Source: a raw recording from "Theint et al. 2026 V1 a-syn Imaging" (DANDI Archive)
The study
The authors inject alpha-synuclein pre-formed fibrils, which seed aggregates, or a control solution into primary visual cortex (V1) of Thy1-jRGECO1a mice, then image the awake mice through a cranial window over the following months, to model cortical pathology of Lewy body dementias.

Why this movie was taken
It is one of many sessions, spontaneous or with drifting gratings, collected at several months after injection to measure neuronal activity; it was not chosen for what it shows. Mouse 285, awake and head-fixed, faces a black screen 8 months after injection; no stimulus is given. The file does not say whether it got fibrils or control. Two-photon imaging, upper layers of V1, depth not given. Left: jRGECO1a fluorescence (brighter when neurons and processes fire; it does not report aggregates). Right: dF/F of the same field against each pixel's 30th percentile, 0% black to +67% white; faint flickering grain is photon noise. Excerpt of a 3000-frame, 10 Hz recording: raw frames 588-1187, 4 averaged per frame (0.4 s), 0-59.6 s. Pixels 1.1 µm, each panel about 410 µm wide. Rigidly aligned and smoothed; motion in depth and bleaching are uncorrected.

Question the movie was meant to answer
What spontaneous activity, if any, do neurons and processes in this field show, where and when?

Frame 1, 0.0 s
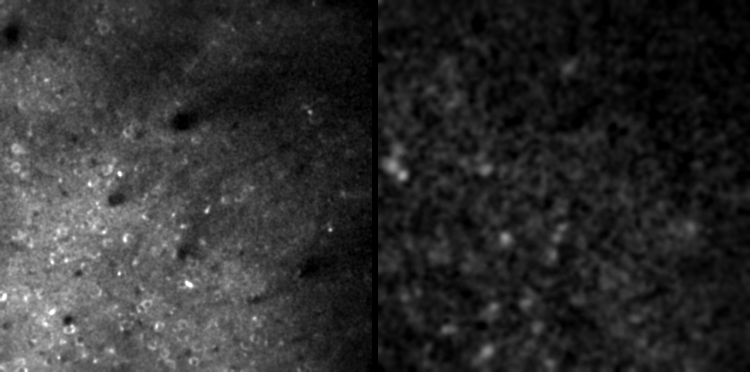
This is a sheet of upper-layer V1 in an awake mouse, where excitatory neurons sit in a dense mesh of dendrites and axons, the neuropil. In Thy1 lines, mainly pyramidal cells carry the sensor. When a cell spikes, voltage-gated channels admit calcium, which binds jRGECO1a's calmodulin domain and brightens it. In Thy1-jRGECO1a mice the signal then halves within about 0.11–0.18 s (PMC6181368), so a signal lasting longer than about a second implies continued spiking. Many somata appear as rings because the sensor fills cytoplasm but is largely kept out of the nucleus. Blood vessels carry no sensor and probably account for the dark gaps. Compact bright spots may be filled cells or sensor stored in lysosomes, known in these lines (PMC6181368), so resting brightness alone is not activity.

With only a black screen, firing should come from ongoing cortical and thalamic input and from behavioural state. The recording asks which cells fire, and whether together.

At the start few somata are active. A small cluster at the edge of the brighter side coincides with ring-shaped somata, the strongest near 40% dF/F, and isolated signals lie over other cells. The neuropil is already modestly raised, averaging about 4–8% dF/F and most in the lower field, so background drive is not at its lowest. One frame cannot tell whether these transients are rising or decaying.

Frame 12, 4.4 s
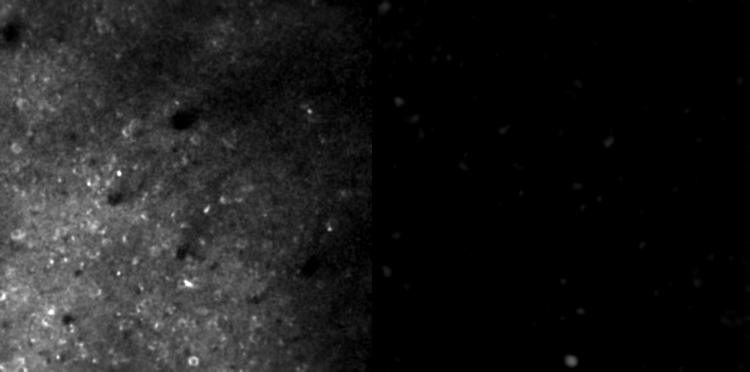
Pyramidal cells fire sparsely and mostly one at a time, with no shared burst. One soma lower in the field flashes for a single 0.4 s step at 0.4 s. The edge soma active at 0.0 s keeps its jRGECO1a signal at 40–59% dF/F through 2.0 s and fades by 2.8 s; this sensor decays far faster, so the cell probably fired repeatedly rather than once. A ring-shaped cell at the lower edge jumps up at 1.2 s and stays strong through 4.0 s with two peaks, so it too kept spiking. Two other cells reach the top of the scale at 3.6 s, joined by a third, while another near the centre is prominent only at 1.6 s. This staggered timing fits separate local inputs better than one common drive.

By 4.4 s the whole neuropil drops, leaving total fluorescence about 10% below its median. Cell outlines stay as sharp as before, and the stable bright spots keep their brightness above the surrounding tissue, as neither a focal shift nor a general loss of light would allow. Calcium in axons and dendrites has therefore probably fallen across the field, a brief lull in local and incoming activity. Somatic signals vanish with it, except in the lower-edge cell.

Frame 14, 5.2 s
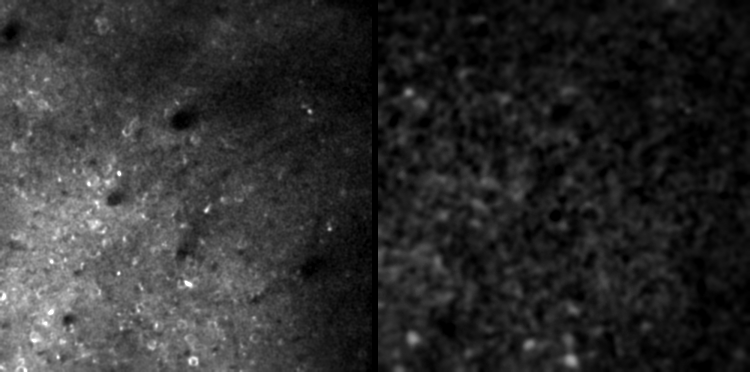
The neuropil swings from its lull to a field-wide rise within 0.8 s. At 4.8 s fluorescence is still about 8% below its median, only faint patches appear on the brighter side, and the lower-edge pyramidal cell remains the one clearly active soma. By 5.2 s jRGECO1a dF/F is raised across nearly all the neuropil, strongest on the lower part of that brighter side, while the large vessel stays dark. A soma near the lower edge brightens in the same 0.4 s, with weaker ones, alongside the persistently active cell.

The cells, vessel and stable bright spots look the same on both sides of this change, so the focal plane has not noticeably moved. Calcium entering many axons and dendrites together is the better explanation. In mouse V1, neuropil fluctuations not tied to a stimulus are coherent over at least 200 µm (PMC5519560), which fits a field this size rising as a unit. The source is not shown; returning cortical or thalamic input, perhaps linked to arousal or movement of the animal, could load axons and dendrites this quickly and recruit some somata.

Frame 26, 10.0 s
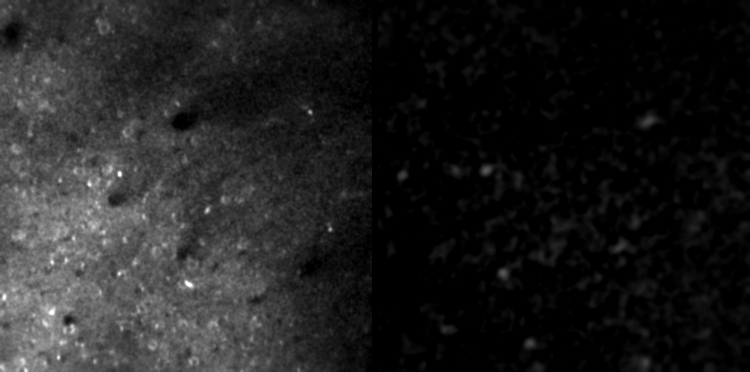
Pyramidal cells now fire in large, brief, staggered bursts. The lower-edge-corner soma that lit at 5.2 s strengthens at 6.0 s and is nearly gone by 6.8 s, while another at the edge of the brighter side is active at 6.0–6.4 s. A single cell dominates 6.8 s and has faded by 7.6 s.

The strongest activity comes at 8.4 s. A cell that had already burst at 7.2 s and was decaying jumps back to the top of the dF/F scale together with a second soma, with weaker partners, so it fired two bursts about a second apart. Short processes radiate from it at the peak, probably proximal dendrites filling with calcium. It is still bright at 9.2 s, too long for one transient of this sensor, so spiking probably continued. Several cells bursting in one 0.4 s step suggest loosely shared input exciting a small subset.

The persistent lower-edge cell peaks again at 6.4 s, is clear at 7.6 s and stops by 8.4 s.

Neuropil dF/F falls at 6.0 s, partly recovers, dips at 7.6–8.0 s, rises at 8.4–8.8 s and is low by 10.0 s. Cell outlines and stable bright spots persist through that last fall, so background calcium has probably declined rather than left focus.

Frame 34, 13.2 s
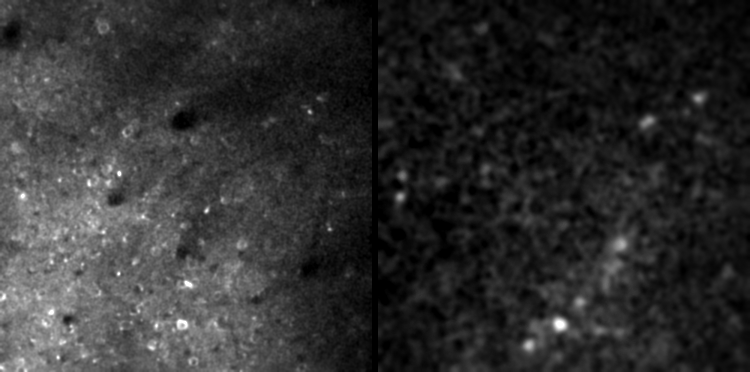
Pyramidal cells return to sparse, staggered firing, ending in a sharper, more clustered burst. A soma toward the lower edge is active at 11.6 s and still at 12.0 s, when a neighbour joins it; both are gone by 12.8 s, as short spike bursts followed by calcium clearance would give. A cell on the dimmer side of the field holds its jRGECO1a signal from 12.4 to 13.2 s, so it probably kept spiking, while another nearby appears at 12.8 s.

By 13.2 s a ring-shaped soma near the lower edge jumps from baseline to the top of the dF/F scale within 0.4 s. Its ring was already faintly outlined at 12.4 s, so this is a spike burst in a cell that was in view. Weaker somata rise with it, perhaps through shared local input, and a diffuse strip beside one of them brightens in step, probably dendrite or local neuropil carrying calcium.

Before this, at 10.8 s, the neuropil falls to about 10% below its median fluorescence. At 11.2 s it recovers first in the upper part of the field. Stable bright spots are unchanged, so the recovery is an uneven return of background activity rather than the cortex tilting out of focus.

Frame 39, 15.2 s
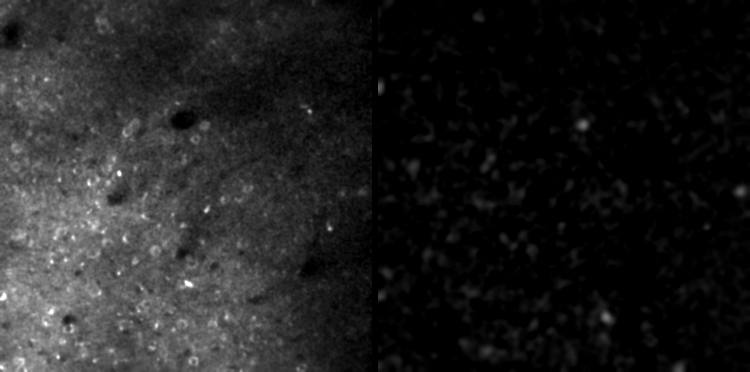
The clustered burst decays within about a second, and firing passes to a few other cells before the background falls. The dominant lower soma is weaker at 13.6 s and back near baseline by 14.0 s, consistent with calcium clearance. The soma beside the diffuse strip peaks at 13.6 s and fades at 14.0 s; the strip follows the same course, which favours calcium in its dendrites or nearby neuropil.

At 14.0 s a cell in the bright cluster beside a small vessel fires, dimming at 14.4 s; another, below the large vessel, is raised at 13.6–14.0 s, then drops. This handover suggests separate local inputs.

By 15.2 s neuropil dF/F falls field-wide, yet a ring-shaped soma at the rim of the large vessel brightens from near baseline to about 29% dF/F and is fading by 15.6 s. Its outline was already faintly present at 14.8 s, and stable bright spots elsewhere have kept their brightness, so this is most likely spiking in one cell. The pairing is informative: the surrounding axons and dendrites can lose calcium, probably because less input arrives, while an individual pyramidal cell still fires.

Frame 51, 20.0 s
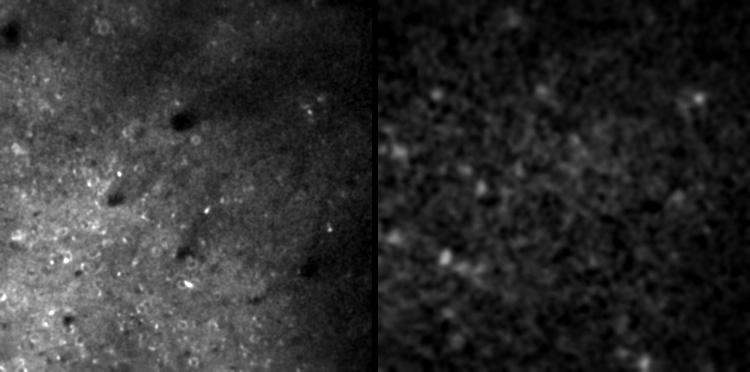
The cortex comes out of a deep lull, and firing reappears cell by cell before a broader, weaker activation. At 16.0 s fluorescence is about 14% below its median while cells and stable bright spots remain sharp and no soma is clearly active, so this is probably a moment of very low activity. Neuropil recovers over the upper field first at 16.8 s and is more even by 18.4 s.

Two touching somata at the upper edge fire in sequence: the smaller partner at 17.6 s, then the neighbouring ring at 18.0 s as the partner fades, and both are low by 18.4 s. That order could reflect a connection or separately timed inputs; two transients cannot tell. A cell cut by the edge of the brighter side also saturates at 18.0 s. A cell on the dimmer side stays active from 17.6 to 18.4 s, is lost at 19.2 s and returns at 20.0 s, suggesting repeated bursts. A soma near the small vessel dominates 18.8–19.2 s, then falls sharply.

By 20.0 s neuropil dF/F rises modestly with several scattered somata, including a ring with diffuse signal beside it. Shared synaptic input is plausible, since this rise occurs with the tissue in focus.

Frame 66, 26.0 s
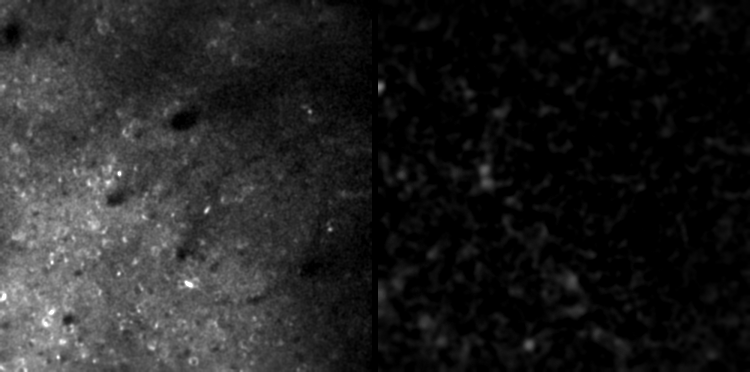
Pyramidal cells pass activity between different small groups, with one very large burst among them. The scattered somata of 20.0 s fade by 20.8 s, consistent with brief firing and calcium clearance. A ring-shaped soma beside the small vessel near the lower edge peaks at 21.6 s and is fading at 22.0 s. At 22.4 s the upper-edge ring, already raised at 22.0 s, fires so strongly that its whole body saturates; it is the largest local signal so far, and its touching partner is raised too. Thirteen or so sites are active at 22.8 s as neuropil rises.

Two neighbouring somata at the edge of the brighter side follow, saturating at 22.8–23.2 s. By 24.0 s both have dropped and a different set nearer the centre has lit up. In one of these, a soma touching the steady, elongated bright body below the central vessels, a thick process fills along with the cell, probably an apical dendrite loaded by back-propagating spikes; the bright body itself hardly changes. This turnover fits successive local ensembles better than one synchronous event.

Neuropil rises at 24.8–25.6 s, most on the brighter side, then falls by 26.0 s. Rings and vessel outlines stay sharp, so background calcium has probably dropped rather than left focus.

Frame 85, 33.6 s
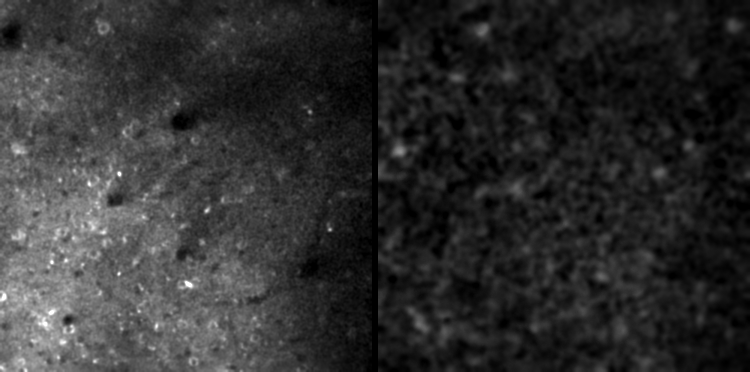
Sparse firing continues through a brief real movement, stops in the deepest lull so far, and then returns. At 27.2 s the upper-edge ring fires strongly, with weaker, scattered partners, and fades by 28.0 s; its outline stays visible, so this was probably a spike burst. Stable bright spots lose 11–17% of their contrast and cell outlines blur from 27.2 to 28.0 s, so the tissue probably did shift then and smaller signals there are less certain. A cell near the edge on the brighter side still glows at 28.4 s.

By 29.6 s fluorescence is about 15% below its median, dF/F is zero everywhere and no soma is active. Rings, vessels and bright spots are sharp again, which a focal shift or loss of light would not leave. The neuropil has most likely lost calcium, so the network was probably close to quiet for more than a second.

Scattered somata return from 30.4 s, one near the lower edge saturates at 32.0 s, and another on the dimmer side fires at 33.2 s. By 33.6 s neuropil is modestly raised across the field and the upper-edge soma is weakly active. Shared synaptic input, perhaps arousal-related, could do this.

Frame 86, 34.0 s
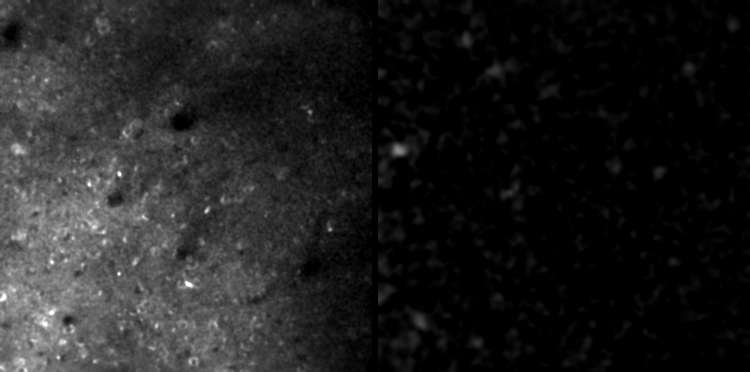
The modest neuropil rise of 33.6 s is lost within 0.4 s, as fluorescence goes from about 5% above its median to 4% below. Published half-decay times for this sensor in Thy1 mice are 0.11–0.18 s (PMC6181368), so input that simply stops can account for a fall this fast. The tissue stays in focus across the change, with the upper-edge ring still outlined and the stable bright spots as bright as before, so brain movement is not needed to explain it.

The upper-edge cell therefore has little calcium left; it has most likely stopped firing rather than slipped out of view. Against this fall, the soma near the edge of the brighter side keeps its jRGECO1a signal almost unchanged, at about 35% dF/F. A sensor this fast would have faded, so that cell was probably still spiking while most of its neighbours' processes went quiet. A drop in shared drive, with one cell held active by its own input or intrinsic excitability, fits this better than a single cause acting on all cells alike.

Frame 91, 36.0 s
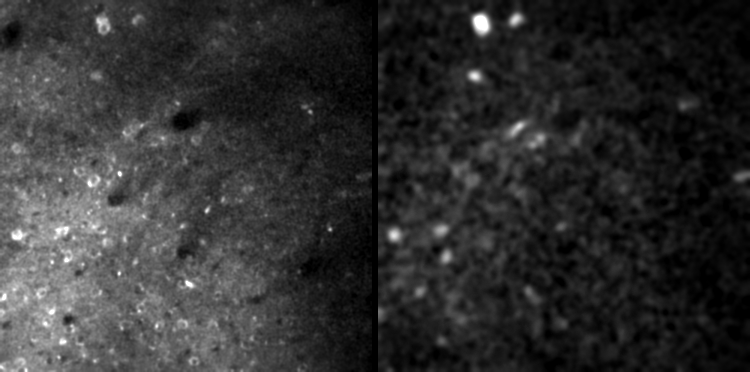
Pyramidal cells emerge from another lull in a strong, spreading activation. From 34.4 to 35.2 s fluorescence lies 10–13% below its median with cells and vessels still in focus, so calcium in the neuropil is probably low, and no soma is clearly active beyond a faint trace near the edge of the brighter side.

At 35.6 s the upper-edge ring jumps from near zero to the top of the scale, far above the recovering neuropil, a spike burst that leads the field. Two nearby somata brighten with it, at about 30–40% dF/F, and strengthen at 36.0 s. By then its touching partner has joined with an equally large signal, several somata on the brighter side are active, and neuropil has risen. This order suggests input recruiting a local group first, then others, perhaps with arousal.

A small elongated streak near the large vessel is bright at 36.0 s only. It might be a process or the edge of a soma. The vessel keeps its usual width and the stable bright spots keep their contrast, so brief calcium entry is more likely than movement.

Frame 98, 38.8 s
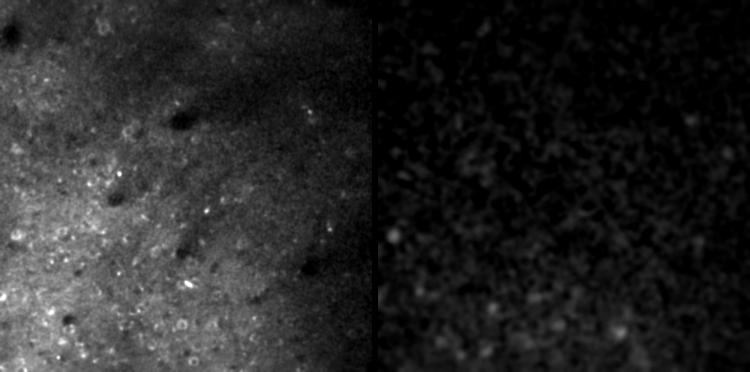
The strong activation of 36.0 s spreads and then breaks up into brief firing by other cells, as if a shared drive faded and local inputs took over. The upper-edge ring dims sharply by 36.4 s and is nearly lost by 36.8 s, while its neighbour fades more slowly. Neuropil dF/F peaks around 36.4 s as the soma at the rim of the large vessel lights up. That soma, the one active at 15.2 s, reaches the top of the scale at 36.8 s while neuropil falls, so it is spiking on its own account.

At 36.8–37.2 s the soma touching the steady bright body below the central vessels fires again, and the same thick process fills with it, as at 24.0 s. A small ring on the other side of that body brightens too, so two neighbours were probably recruited. By 37.6 s different somata on both sides of the field are active.

An edge cell on the brighter side, low after 36.0 s, saturates at 38.4 s, probably a second burst. It is fading at 38.8 s as neuropil falls more over the upper field than the lower. The tissue is in focus then, so the split reflects uneven background activity rather than tilting.

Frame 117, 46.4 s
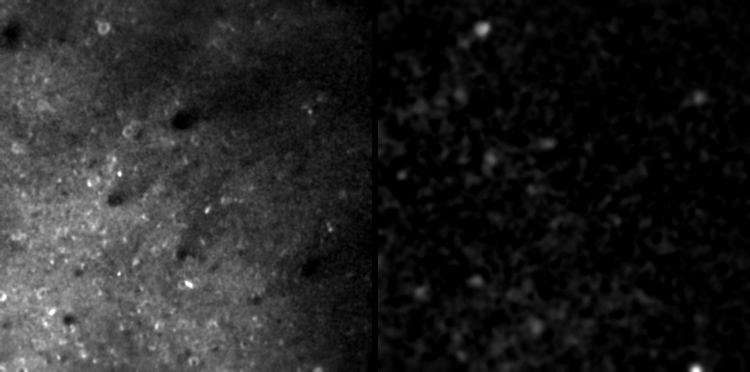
Pyramidal cells keep passing firing between small, changing groups, between two more lulls. At 40.0 s the upper-edge cell and a soma in the central bright cluster are active above modestly raised neuropil. At 41.2–41.6 s fluorescence is 10–13% below its median. It rebounds by 42.0 s, mostly on the brighter side, with the cell that burst at 7.2 and 8.4 s firing again, and falls once more at 42.8 s. The tissue stays in focus throughout, so these are probably real swings in neuropil calcium; dF/F is damped where the field is dim, which may exaggerate the side-to-side split.

The soma at the vessel rim leads the next recovery, saturating at 43.2–43.6 s. By 43.6–44.0 s a ring below the large vessel, the brighter-side edge cell and several others have joined as neuropil rises, so some shared input is plausible. By 45.2 s these have largely given way to other somata on both sides.

A cell on the dimmer side fires from 45.6 s into 46.4 s. At 46.4 s the upper-edge ring is active again at about 40% dF/F. A soma cut by the lower border, rising since 46.0 s, saturates the scale; with no movement evident, it is most likely firing.

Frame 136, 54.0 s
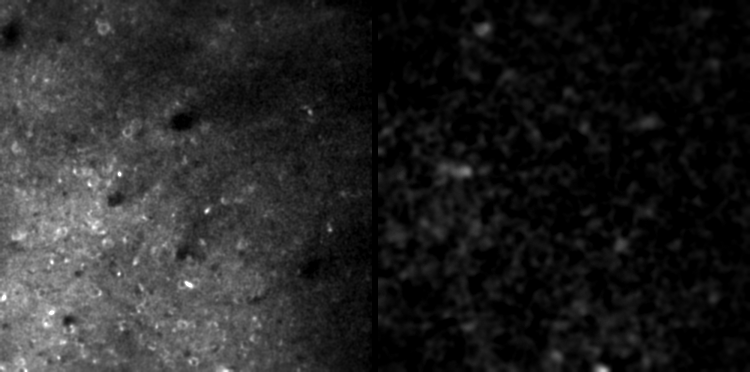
The upper-edge ring fires repeatedly while its partners keep changing. Its jRGECO1a signal is about 40% at 46.4 s, absent at 47.6 s, at the top of the scale at 48.8–49.2 s and low at 50.4 s. It rises to 27% at 51.6 s and saturates at 52.0 s, then is low by 52.8 s, so these are separate bursts with calcium clearance between. At 51.6 s the neuropil is about 13% below its median and almost nothing else is above baseline. The tissue is in focus, so this cell begins firing while local and incoming activity is at its lowest, ahead of the general recovery.

Around it, the border soma and the cell on the dimmer side stay active to 46.8 s and fade within a second. Two touching bodies fire at 48.8–49.2 s and are gone by 50.0 s, as an edge cell on the brighter side takes over at 49.6 s; lower-field neuropil then rises at 50.4 s. At 52.8 s a cell beside the small lower vessel fires, as does another that showed a faint ring at 47.6 s, probably recruited twice. By 54.0 s both have faded, the central cluster is modestly active, and a second soma at the lower border has come on abruptly. This turnover still fits changing local inputs.

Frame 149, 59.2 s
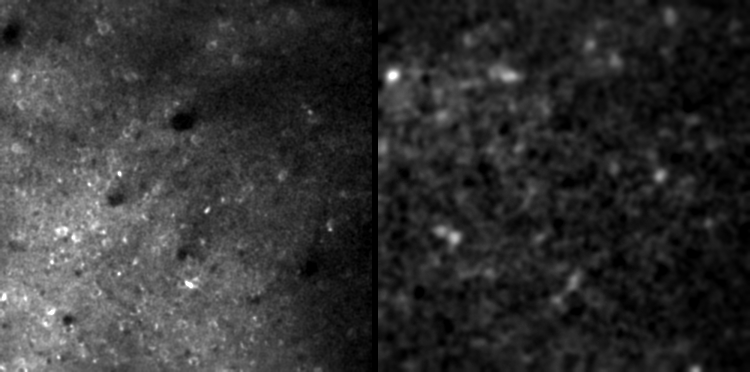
Pyramidal cells keep handing activity between small groups, ending in the upper-edge ring's isolated burst and then a wider rise. By 54.8 s the upper-edge ring, still raised at 54.4 s, and the central cluster have given way to several somata on the brighter side. These fade as neuropil falls through 55.6 s to a lull at 56.0 s, about 8% below median fluorescence and with the tissue in focus, so both probably reflect less firing.

At 56.4 s the upper-edge ring's touching partner fires as the field recovers. At 56.8 s a cell near the centre fires. The soma at the rim of the large vessel is active at 56.8–57.2 s and still visible at 57.6 s against falling neuropil.

At 58.4 s the upper-edge ring saturates the scale while neuropil is only modest, strong evidence for its own spike burst rather than a field-wide change; it is low by 59.2 s.

By then neuropil, scattered somata and an edge cell on the brighter side brighten together. The soma touching the steady bright body fires again more weakly, about 34% dF/F, with its thick process. Stable bright spots are nearly unchanged, so shared input is the better explanation, although the many altered outlines leave room for a small focal shift.

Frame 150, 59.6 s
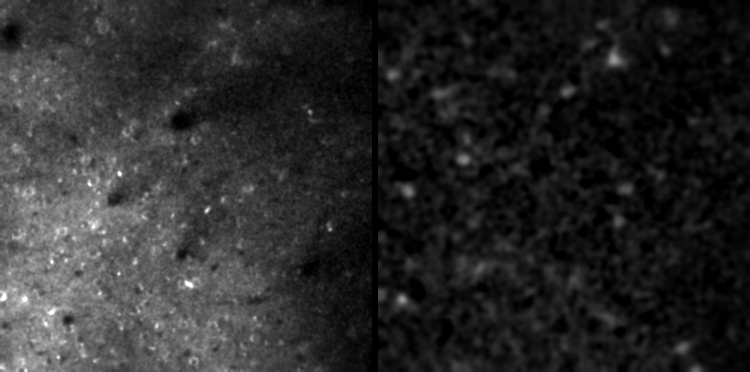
The broad rise of 59.2 s loses a little under half its dF/F within 0.4 s as another scattered set of pyramidal cells stands out. Mean neuropil dF/F goes from about 8% to 5%, a fall well within this sensor's fast decay, and stable bright spots stay constant, so a shared input that has begun to fade explains it without tissue movement. The saturated soma at the edge of the brighter side drops to 28% dF/F, as calcium clearance after a brief burst would give. The soma touching the steady bright body and its process also dim, while the body itself stays as bright as before.

Against the falling background, a soma in the upper part of the dimmer side strengthens from 28% to 39% dF/F, and several others appear on both sides, so these cells are probably spiking now. The excerpt ends with sparse, staggered activity over a moderately active neuropil. Nothing in it distinguishes fibril from control tissue.

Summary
Thy1-jRGECO1a neurons, mainly pyramidal cells, brighten as spikes admit calcium; in these mice the signal halves in about 0.11–0.18 s (PMC6181368), so longer signals mean continued spiking. With no stimulus, firing should come from ongoing cortical and thalamic input and behavioural state. Most activity was sparse and staggered. A lower-edge cell fired almost continuously from 1.2 to 7.6 s. Larger bursts recruited loose groups at 8.4, 13.2 and 22.4–24.0 s, with membership changing within about a second. An upper-edge ring and its touching partner fired repeatedly from 17.6 s. The broadest recruitment began with that ring and two neighbours at 35.6 s, spread by 36.0–36.4 s, and gave way to other cells by 36.8–37.6 s. Neuropil rose and fell together across the field. Lulls 8–15% below median fluorescence came at 4.4, 10.8, 16.0, 29.6, 34.8, 41.6, 42.8, 51.6 and 56.0 s. Tissue stayed in focus in all of them, and stable bright spots kept their contrast, so they probably show real falls in neuropil calcium. Clear tissue displacement appeared only at about 27.2–28.0 s.

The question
Largely answered. Individual somata clearly show spontaneous activity: brief transients scattered on both sides of the field, mostly staggered, occasionally in small clusters. The best evidence is somata rising far above neuropil around rings already visible, such as the upper-edge ring at 22.4, 35.6 and 58.4 s and the lower ring at 13.2 s. Processes were active too: a thick process filled with its soma at 24.0, 36.8 and 59.2 s, short processes radiated from a bursting cell at 8.4 s, and a diffuse strip brightened at 13.2–13.6 s. The neuropil fluctuated across the whole field (rises at 5.2, 33.6, 36.0 and 59.2 s), and more somata were active when it was high: on average about eight detected sites in the highest frames against fewer than one in the lulls. Spike counts, complete silence and fibril effects cannot be judged.

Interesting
1. The upper-edge ring fires repeatedly (18.0, 22.4, 27.2, 35.6, 46.4, 48.8, 52.0, 58.4 s) with changing partners, and its touching neighbour fires at 17.6, 36.0, 41.6 and 56.4 s. At 35.6 and 51.6 s the ring leads the field out of a lull, but the pair's link to lull endings was no stronger than chance here. It may be unusually excitable or receive strong local input. Repetition is fairly certain; abnormality is a guess. Event rates compared across sessions and with identified control mice would test it.

2. The elongated bright body below the central vessels stays steady, while a soma touching it fires at 24.0, 36.8–37.2 and, more weakly, 59.2 s with a thick process, probably its apical dendrite. Confidence is high that the soma fires, moderate for dendritic calcium loaded by back-propagating spikes. The body may be stored sensor or a filled, stressed cell; confidence there is low. Faster volumetric imaging and later histology would help.

3. The lulls are field-wide, last about 0.4–1.6 s and recur irregularly; a 6 s rhythm was not distinguishable from chance. Similar falls occur in another session of this mouse and in another mouse, so they are not peculiar to this recording. They could be brief withdrawals of shared input linked to arousal. Confidence is fairly high that they are neuropil calcium, low for the cause. Pupil and locomotion recording, with a calcium-insensitive reference fluorophore, would test this.

